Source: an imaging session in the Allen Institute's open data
# Deep visual cortex registers changes the mouse misses, and falls briefly quiet when it licks

The mouse in this session had a lopsided habit. Its job was to lick whenever one familiar picture was replaced by another, and its choices sorted the eight pictures into two sets of four. While it was working, it reported 43 of 43 changes from one set to the other, but only 9 of 42 changes in the opposite direction. Excitatory neurons deep in its primary visual cortex showed no such blind spot. Their joint activity marked 39 of the 43 changes one way and 39 of the 42 the other way.

The large difference between success and failure came after the decision. For about a second after a rewarded lick, these neurons lost three quarters of their activity, and fast licking without water quietened them almost as much. The same patch of cortex held another surprise: one cell in six was active mainly between pictures and was turned down by each flash.

## The circuit and the experiment

Primary visual cortex (V1) receives signals from the eye through the thalamus. Its excitatory neurons respond to patterns in small parts of the visual field, while local inhibitory neurons regulate when and how strongly they fire. The cells here lay 375 micrometres below the surface, a depth usually assigned to layer 5, which sends output to other cortical areas and to subcortical centres. The genetic label marks excitatory cells broadly, so their layer and targets are not confirmed.

A two-photon microscope followed 148 cells 31 times a second through the calcium indicator GCaMP6f. "Activity" below means calcium events, which reflect bursts of spikes better than single spikes. A silent cell is one with no detected event.

The mouse, an adult female, was head-fixed on a running disc and had seen these pictures in 20 earlier sessions. A picture appeared for 250 milliseconds, followed by 500 milliseconds of grey, and repeated until another took its place. A lick within 750 milliseconds of a change earned water, while licking too soon postponed the change. Occasionally a flash was left out. The task lasted an hour, with five minutes of grey before and after it and a short film at the end.

The mouse worked for about 42 minutes, in two stretches, and reported 93 of 140 changes during them. In the remaining, idle time it often ran but reported only 1 of 97. All measurements below come from this one session, and other work is named where it is used.

## Few cells answer each flash, but the population names the picture

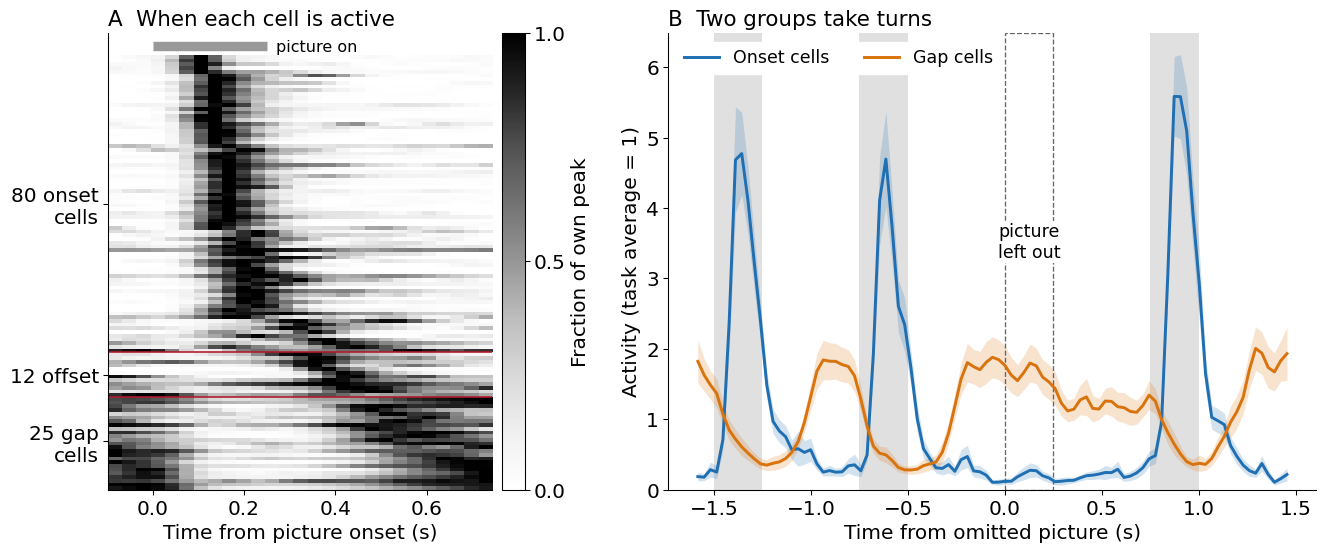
Panel A shows when each responsive cell is active during the flash cycle. Eighty cells, 54% of the population, responded to the onset of at least one picture. Their activity began about 65 milliseconds after the picture appeared and peaked at about 130. Twelve more responded mainly just after a picture disappeared.

The onset cells were selective. The typical cell's second-best picture drew only a third of the response to its best. A repeated flash activated about 5 of the 148 cells, and the ten busiest cells supplied 48% of all activity during the task. Even so, the whole population's fluorescence in the first quarter second identified the picture on 97% of flashes, judged on stretches of the session not used to learn the patterns. Detected events alone identified 86%.

Thirty-one cells had no clear relation to the flashes, yet 28 of them responded repeatably to the film. They were probably quiet because none of the eight pictures put the right pattern in the part of the scene they monitor.

## One cell in six is active between pictures

Twenty-five cells, or 17%, kept the opposite rhythm. During a picture, the typical one fell to 27% of its activity in the grey gap. As a group they lost half their activity within about 65 milliseconds of picture onset, just as the onset cells were starting. They were halfway recovered about 200 milliseconds after the picture ended. Although only one or two were active in an average gap, these gap cells produced 30% of all activity in the task and 63% of the activity late in the gaps.

The rhythm was the same whether the mouse ran or stood still. It runs opposite to the glow of the surrounding mesh of axons and dendrites, called neuropil, and was visible before that glow was subtracted, so neither stray light nor its removal created it.

A cell that becomes active before each flash might be anticipating it. In the upper layers, inhibitory VIP cells ramp up between familiar pictures and climb further when one is omitted, whereas such ramps are rare in excitatory cells (Garrett and colleagues, eLife, 2020). As a group, the gap cells did not climb. When a flash was left out they carried on, sagging by about a third, until the next real picture cut them off (panel B). One of the busiest was a clear exception, doubling its activity during omissions.

Many of these cells probably fire on their own until a picture recruits inhibition which interrupts them. In the long grey periods outside the task, 15 of the 25 kept at least half their gap activity. But the pictures also shaped what happened in the gaps. In 19 cells, gap activity depended on the preceding picture, and the typical gap cell was more than twice as active after its best picture as after the others. The group's late activity identified that picture 30% of the time, against 12.5% by chance. Some gap activity may therefore be a slow response to the picture's disappearance, or a rebound from inhibition.

Such cells were unexpectedly common. A survey using gratings found that suppression by high contrast was rare in excitatory cells, including those of layer 5 (Millman and colleagues, eLife, 2020). Its stimuli and criteria differed, so whether long training on flashed pictures enlarges this group remains open.

## One showing does most of the adapting

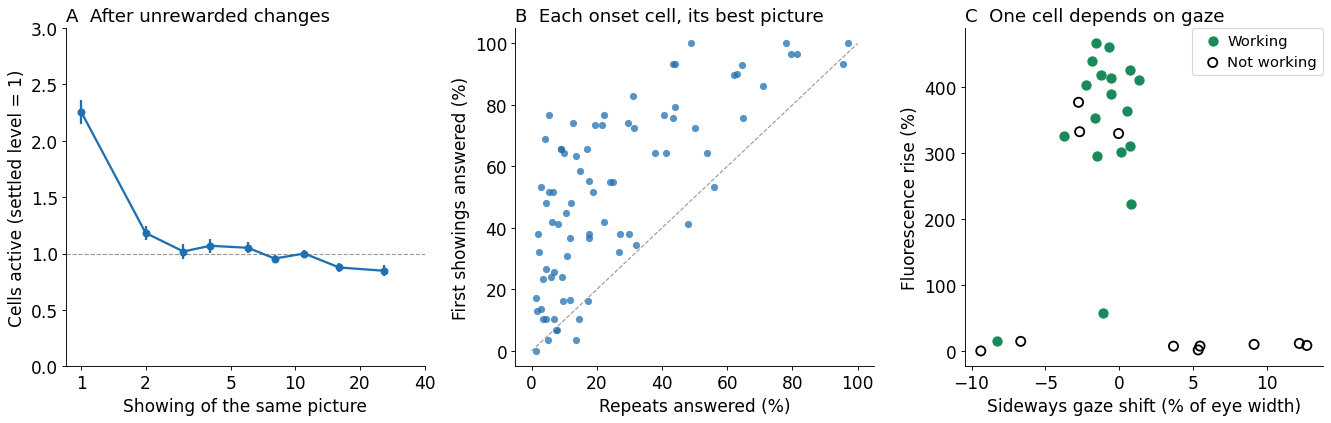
A changed picture activated 14.6 cells on average, compared with 5.4 for a repeat. The decline was abrupt. After unrewarded changes, where drinking could not interfere, the first showing recruited 2.3 times the settled number of cells and the second only 1.2 times (panel A). A slow tail took the count to 0.85 of the settled level after twenty or more repeats.

The typical onset cell answered 53% of first showings of its best picture but only 17% of repeats (panel B). Forty-six of the 80 responded significantly more to first showings, and none significantly less. Twelve cells still answered more than half of the repeats. A small dependable core therefore keeps reporting which picture is present, while a larger group joins mostly when it is new.

Recovery was slower than the decline. An omission stretched the pause from 0.5 to 1.25 seconds, and the next flash recruited just 25% more cells than the one before it, far short of a real change.

The loss also seemed specific to the picture. In 55 cells that responded to more than one, the response to the best picture was no smaller when the preceding picture had also driven the cell (median ratio 1.03). That argues against simple fatigue of the cell, although the preceding drive was often weak. A better candidate is depression of the particular synapses that a picture uses, in V1 or earlier. Models built on this mechanism reproduce adaptation in the same task (Hu and colleagues, PLoS Computational Biology, 2021). Weakened synapses would hold the memory of the last picture, and a new picture would stand out by arriving through fresh ones.

## The cells register the changes that the mouse misses

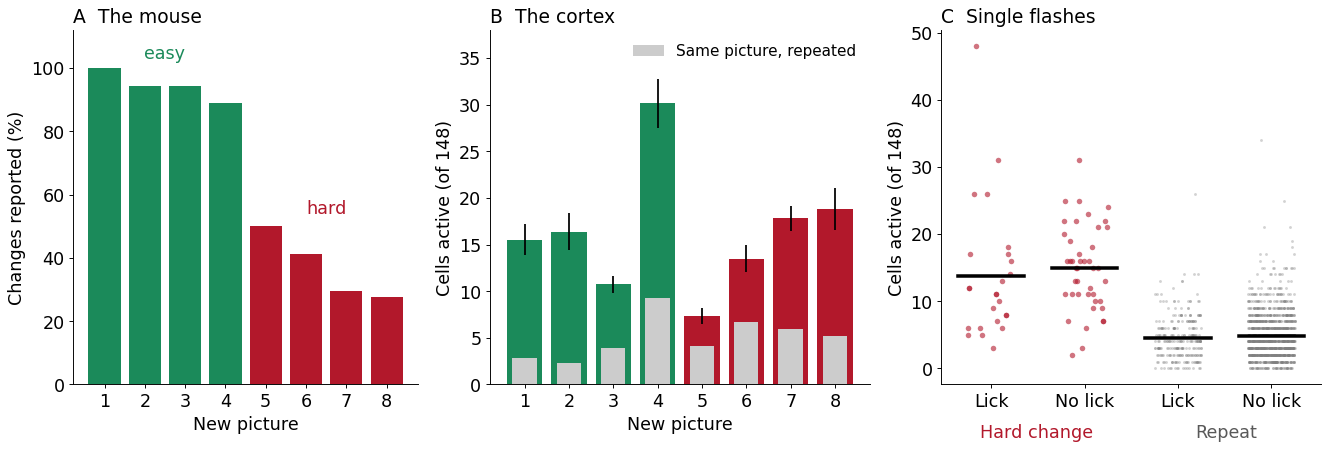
While working, the mouse reported 89–100% of changes to four "easy" pictures and 28–50% of changes to four "hard" ones (panel A). The habit was stable. The four best pictures from the first half of these trials yielded 38 reports out of 40 in the second half, and the other four yielded 11 out of 30. The direction of a change mattered greatly, so the trouble cannot just be that some pairs look alike. Asymmetries of this kind were also found in the 2021 study, where synaptic depression partly accounted for them.

In these cells, the size of the response did not explain the habit (panel B). The two pictures that the mouse reported least often each recruited 18 or 19 cells, more than three of the four easy pictures did. Among hard changes, 13.8 cells responded on the 25 that the mouse reported and 14.9 on the 43 it missed (panel C).

The population identified the new picture on 46 of the 47 changes missed during work. A weighted sum of the cells' activity, set to mistake only 5% of repeats for changes, detected 91% of missed changes and 88% of reported ones on held-out trials. Using fluorescence instead of events lowered these figures to 68% and 71%, or to 53% and 66% with the neuropil fully subtracted, so a modest advantage for reported changes is possible.

Adaptation may also contribute to the habit. Easy pictures tended to show a larger ratio of first response to repeated response. That ratio correlated with the mouse's success at 0.6 to 0.9 for most measures of activity, but only weakly with the neuropil fully subtracted. With just eight pictures, the link remains unproven.

The information needed for a correct answer was nonetheless present in V1 on most misses. A reasonable guess is that later circuits weight the pictures unequally, treating some as better reasons to lick. In keeping with this, the mouse also licked more at mere repeats of easy pictures than of hard ones, 24% against 15%, when it had not licked for at least three seconds.

## Before a mistaken lick, the cells show an ordinary repeat

If mistaken licks arose from chance bursts in these cells, the flash before them should resemble a change. It did not. The 264 repeats that drew a lick activated 4.6 cells on average, and the 1,364 that did not activated 4.9. The pattern that distinguished changes from repeats was at chance in predicting these licks. Overall fluorescence was marginally higher before them, picking out the lick trial in 54% of comparisons where chance is 50%.

The mouse's own behaviour gave more warning. It was already running more slowly before the flash appeared, at 23 rather than 27 centimetres per second. It then braked to half speed by 0.26 seconds and licked at about 0.42 seconds. Correct licks followed the same braking and came at about 0.48 seconds. The chance of a mistaken lick also grew with waiting, from 2% per flash a second after the previous lick to a peak of 23% after about three seconds. Many of these errors probably began as a timed readiness to act, which the next flash released.

Omissions may be an exception. The flash after one looked like a change to the population 30% of the time. After a pause in licking, that flash drew a lick on 15 of 28 occasions, compared with 19% for ordinary repeats. Partial recovery from adaptation may have misled the animal, although these cells did not reliably predict which of those flashes drew a lick.

## A burst of licking hushes the population

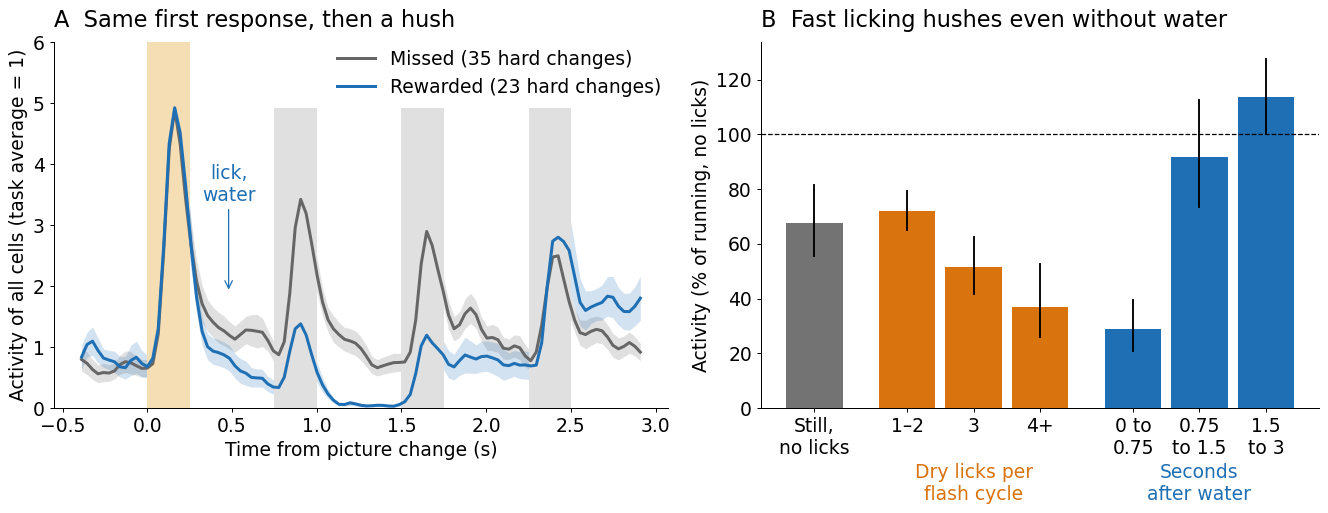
During the flash cycle after a rewarded change, population activity was 24% of that after a missed change to the same picture (95% interval 17–33%). Onset cells and gap cells both lost 70% or more. Of 70 cells active enough to test, 27 were significantly suppressed and none was significantly excited. Between 1.1 and 1.5 seconds after the change, the entire field was silent on 53% of rewarded trials, against 7% of missed ones.

Rewarded changes drew a first response about 40% larger than misses, most of which came in idle time, but the hush was not extra adaptation. For hard changes during work, the first response was the same on rewarded and missed trials, yet the later activity still fell to 25% (panel A). The eye stayed open and the gaze stayed put.

Water was not required (panel B). Relative to running without licking, activity was 72% in flash cycles with one or two dry licks, 52% with three and 37% with four or more. That last figure rests on 47 cycles, 17 of them during work. It is close to the 30% seen just after water arrived, when the mouse licked about six times per cycle. Mistaken licks, typically just two in a row, roughly halved activity for about half a second.

The mouse also stops running to lick. Standing still, mostly in one idle spell, went with activity of 70%, but 61 brief stops without a lick brought no dip. The hush eased before drinking ended. One cycle after its deepest point, with the mouse still licking, activity averaged 93%, though only 65% on trials where it had not begun to move again.

The brain shifts slightly during licking, but this is unlikely to be the main cause. The hush was as deep with small sideways shifts as with large ones. The neuropil, which should be much less sensitive to focus than single cells, also lost about 60% of its response to the next flash. Electrode recordings in the same task point the same way: 86% of reward-modulated V1 neurons were suppressed (Souza and colleagues, Frontiers in Behavioral Neuroscience, 2026).

Because the hush takes in both onset and gap cells, it suggests widespread inhibition or a withdrawal of shared input. Which of these operates is a guess. The likeliest trigger is the switch to vigorous licking, though water may add to it.

## Preferences mostly hold, while response strength moves with the eye

Between the first and last twenty minutes, 52 of the 80 onset cells kept the same best picture. About 61 would be expected from sampling noise alone, so some preferences shifted, although the last period was also mostly idle and the gaze had moved. Activity patterns learned from the first period still identified 89% of pictures in the last, down from 99%.

Response strength was less stable: 33 cells more than doubled their response and 11 lost more than half. This should not be read as learning. The tissue crept during the hour, and cells whose resting brightness rose tended to gain response (rank correlation 0.33), which points partly to changing focus.

Gaze was another source of variation. Even during work, the responses of 43 of the 80 cells depended on horizontal eye position, after allowing for time, running and pupil size. Twenty-four favoured one direction and 19 the other. Eye positions taken from the wrong moments produced only a few such cells. The probable mechanism is that a small eye movement slides the picture across each cell's receptive field.

One striking cell shows how this can mislead (panel C of the second figure). It brightened by more than 200% at the first showing of its picture and fell silent late in the task, when the mouse stopped working, as though it signalled motivation. But it responded strongly on 19 of 20 changes with the eye in its usual position, including all three when the mouse was idle. It failed on all nine with the eye displaced. Eight of those were idle trials, but its responses to repeats during work also faded when the eye moved.

Gaze does not explain everything. Across the population, changes recruited 25% fewer cells when the mouse was idle, while repeats recruited about the same number. Part of that difference survived allowance for gaze, running, pupil size and time. It was absent, however, during the idle minutes at the start of the task, so these data do not establish a pure effect of attention.

## What this patch of cortex does

In this mouse, deep V1 supplied a sparse, accurate report of which picture was present, strongest when the picture had just changed. A second group of cells was active in the intervals and was interrupted by each flash. The early visual report varied with recent pictures and with the direction of gaze, but it said little about whether the working animal would lick on a given trial. That choice was probably made elsewhere, or in cells not sampled here. Its clearest mark on these neurons came afterwards, in the second of near silence as the mouse began to drink.

